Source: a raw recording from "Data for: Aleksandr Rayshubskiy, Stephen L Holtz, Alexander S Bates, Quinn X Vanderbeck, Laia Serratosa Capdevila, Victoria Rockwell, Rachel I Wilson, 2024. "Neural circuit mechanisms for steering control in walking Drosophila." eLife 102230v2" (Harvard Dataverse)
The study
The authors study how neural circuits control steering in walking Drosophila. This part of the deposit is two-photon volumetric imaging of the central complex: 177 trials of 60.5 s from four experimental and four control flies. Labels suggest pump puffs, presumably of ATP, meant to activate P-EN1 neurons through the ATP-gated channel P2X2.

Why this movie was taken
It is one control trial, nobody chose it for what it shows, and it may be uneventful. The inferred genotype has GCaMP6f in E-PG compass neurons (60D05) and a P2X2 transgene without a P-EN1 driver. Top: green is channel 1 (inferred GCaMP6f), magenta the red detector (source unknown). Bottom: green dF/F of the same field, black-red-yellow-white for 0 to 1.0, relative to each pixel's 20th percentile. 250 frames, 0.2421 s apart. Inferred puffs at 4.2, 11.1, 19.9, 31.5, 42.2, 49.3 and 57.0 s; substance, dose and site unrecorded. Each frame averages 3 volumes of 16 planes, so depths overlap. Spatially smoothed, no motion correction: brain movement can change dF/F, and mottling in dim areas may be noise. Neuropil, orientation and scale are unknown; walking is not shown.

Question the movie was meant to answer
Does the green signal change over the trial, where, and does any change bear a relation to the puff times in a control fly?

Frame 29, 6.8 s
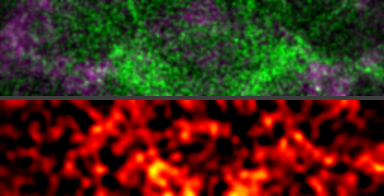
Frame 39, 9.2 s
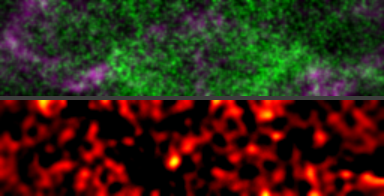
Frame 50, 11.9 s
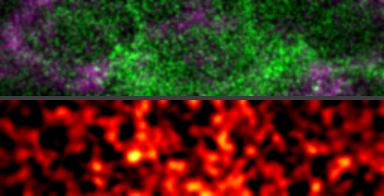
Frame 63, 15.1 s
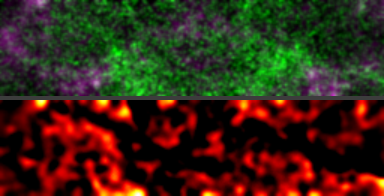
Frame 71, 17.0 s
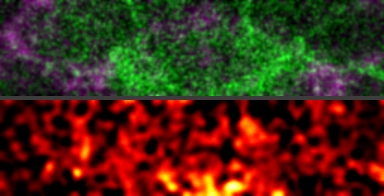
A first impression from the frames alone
Tissue displacements and dark-centre dips may recur at the same ~5 s period as the E-PG passes, shortly before a pass begins. Seen: displacements or dark-centre dips are noted near 4.6-4.9, 9.7-10.2, 15.1, 20.2 and 55.9 s. The first four are about 5 s apart, and the last is about seven such cycles after 20.2 s. Each comes about 0.7-1.2 s before the next E-PG patch (5.8, 10.9, 16.0, 21.1 and 57.1 s). Earlier notes treated the 4.6-4.9 s jolt as puff-related and the others as incidental. Inference: the fly may make a body or head movement once per cycle, so the compass rhythm would be tied to rhythmic behaviour. Alternatively, a rhythmic depth shift contributes to the signal. Either way, the jolt after puff 1 may not be caused by the puff. Other shifts (14.1, 19.4, 42.8, 44.2 and 57.3 s) fit less well, and most middle cycles show no obvious dip, so the pattern could be chance.

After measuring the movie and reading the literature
Brain jolts before compass passes, one recording only
In one recording of one control fly, 8 of 11 sweeps of the compass signal were preceded about 1.2 seconds earlier by a small jerk of the brain, but jerks were far more frequent than sweeps and a second recording of the same fly did not show the lead.

What cannot be tested comes first: walking is not shown and raw volumes are not available, so neither a behavioural cause nor a depth movement can be settled. The one direct replication, another trial of the same fly, came out against the exact claim.

The compass signal crosses the lower edge eleven times, about every 5 s. The first reader saw the tissue jump, or its centre dim, about a second before some passes. The jumps are real: green and red agree, and all five listed moments hold a jolt of 2.8-4.5 pixels. Four of five have a dark centre. But the list is selective. There are 27 jolts, every 2.15 s on average, and the main rhythm is 0.595 Hz, three times the pass rate. Power near 0.2 Hz is above an AR(1) null (p=0.027), yet nearly confined to the first 30 s, and coherence with the passes is absent (p=0.80).

In this movie a jolt stands 1.21 s before 8 of 11 passes in green and 7 of 11 in red, where about 2 are expected; no circular shift reaches this and surrogates give p<=0.002. Passes the reader had not listed give only 3 of 6 (p=0.05-0.09). Most jolts lie elsewhere. In the same fly's trial 10, jolts are as frequent but only 3 of 10 passes have one at that lead (p=0.43), and 5 of 10 at onset (p=0.24). I withdraw an earlier suggestion of coupling there. Fly02's three trials show none reliably; fly03 cannot be tested.

Could the display have produced it? In-plane motion does not make the passes: it predicts 0.4% at the edge against 13% seen. Projection of 16 planes turns depth movement into dimming or shift, and one small red component follows the passes (r=-0.23) while another follows the jolts (r=-0.70). Averaging three volumes (4.1 frames/s) blurs fast movements and could alias leg-rate motion into slow jolts; this is inference. One minute of one trial is a short excerpt.

Puffs are a partial rival: jolts follow five of seven (p=0.018), but three other puffed movies show no such effect. The first jolt stays unassigned.

The nearest paper is the source, PMC12279373, which cuts muscle 16 to prevent brain motion and notes that the bump often moves; the passages read do not relate the two. What is left as new is one unreplicated lead in one movie. Loose timing by a shared movement and chance are about equally likely.

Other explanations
1. Chance alignment of two quasi-rhythmic signals in one minute (about 0.4). For: hypothesis came from these data, 11 cycles, weak held-out support, failure in trial 10. Against: 0 of 201 shifts and surrogates p up to 0.015.
2. Motion makes the passes. In plane, below 0.02: shifting the mean image by the measured displacement changes the edge by SD 0.4%, against 13% seen; raw and registered traces agree at r=0.997. Depth, about 0.1 as a contributor: red at the edge correlates with green at r=0.26, and a small red component (1.5% of variance, third of three tested) has 11.7% of its power at 0.17-0.22 Hz and follows the edge at r=-0.23, 0 of 201 shifts as strong. Bleed-through could give this too.
3. Puffs cause jolts. Open for this movie: jolts follow 4.2, 11.1, 19.9, 57.0 s and weakly 49.3 s, 5 of 7; random puffs p=0.018. Two of the reader's five are among them. Against: trial 10 p=0.86, fly03 p=0.66, fly02 trial 5 p=0.36. The 4.6 s jolt cannot be assigned.
4. Centre dips as calcium. In-plane shift predicts about +1%, dips reach -10 to -17%. Red residual component 1 follows the jolts at r=-0.70, so depth shift, deformation or registration smoothing is a likely source.

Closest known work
Nearest: PMC12279373 (opened, passages): same preparation and indicator, bump moves often, brain motion treated as something to prevent; timing between the two not reported in what I read.
PMC5440168 (opened, passages): E-PG bump follows turning in darkness in head-fixed walking flies; no match for brain motion words.
PMC6395010 (opened, passages): adult fly brain imaging, movement artefacts registered; no compass timing.
PMC10076225 (opened, passages): image movement and proboscis extension in behaving flies; no compass.
PMC4205811 (abstract only): walking flies turn in saccades.
Left as new: only the 1.21 s lead in 8 of 11 passes of one movie, unreplicated.

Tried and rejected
Lag test in a check (p=0.096) was invalid: its null included shifts that move the true peak within the window; redone in checks. Broad cross-correlation n.s. (p=0.25 full, 0.47 band). Window of 0.5-1.5 s: p=0.05-0.06 for all passes at the 1.5 px threshold; 0.004-0.016 for thresholds of 2-3 px, but unlisted passes 0.31-0.53. Power of the displacement window test was 0.60 for 3 px jolts in 8 of 11 passes, so its negatives are weak. Dropping three passes whose jolt follows a puff leaves 1.8 px at -1.21 s (window p=0.26).
Withdrawn: a trial-10 coupling at onset (p<=0.015) had a lag chosen after seeing the data; by counts it is 5 of 10, p=0.24, and over all lags p=0.23 by surrogate.
Jolt-triggered bump change: trial 20 peak at +1.21 s (0 of 201 shifts), trial 10 at +1.45 s, p=0.08: similar lag, not significant. Fly02 trial 19 left side, -0.97 s: 0 of 201 by shift but 0.0775 by surrogate. Fly01 trial 10 right side at -0.24 s: 0 of 201 in one ROI, 0.25 in another.
Not possible: raw z registration, ball or leg tracking, more trials of fly 01. Searches ran out.

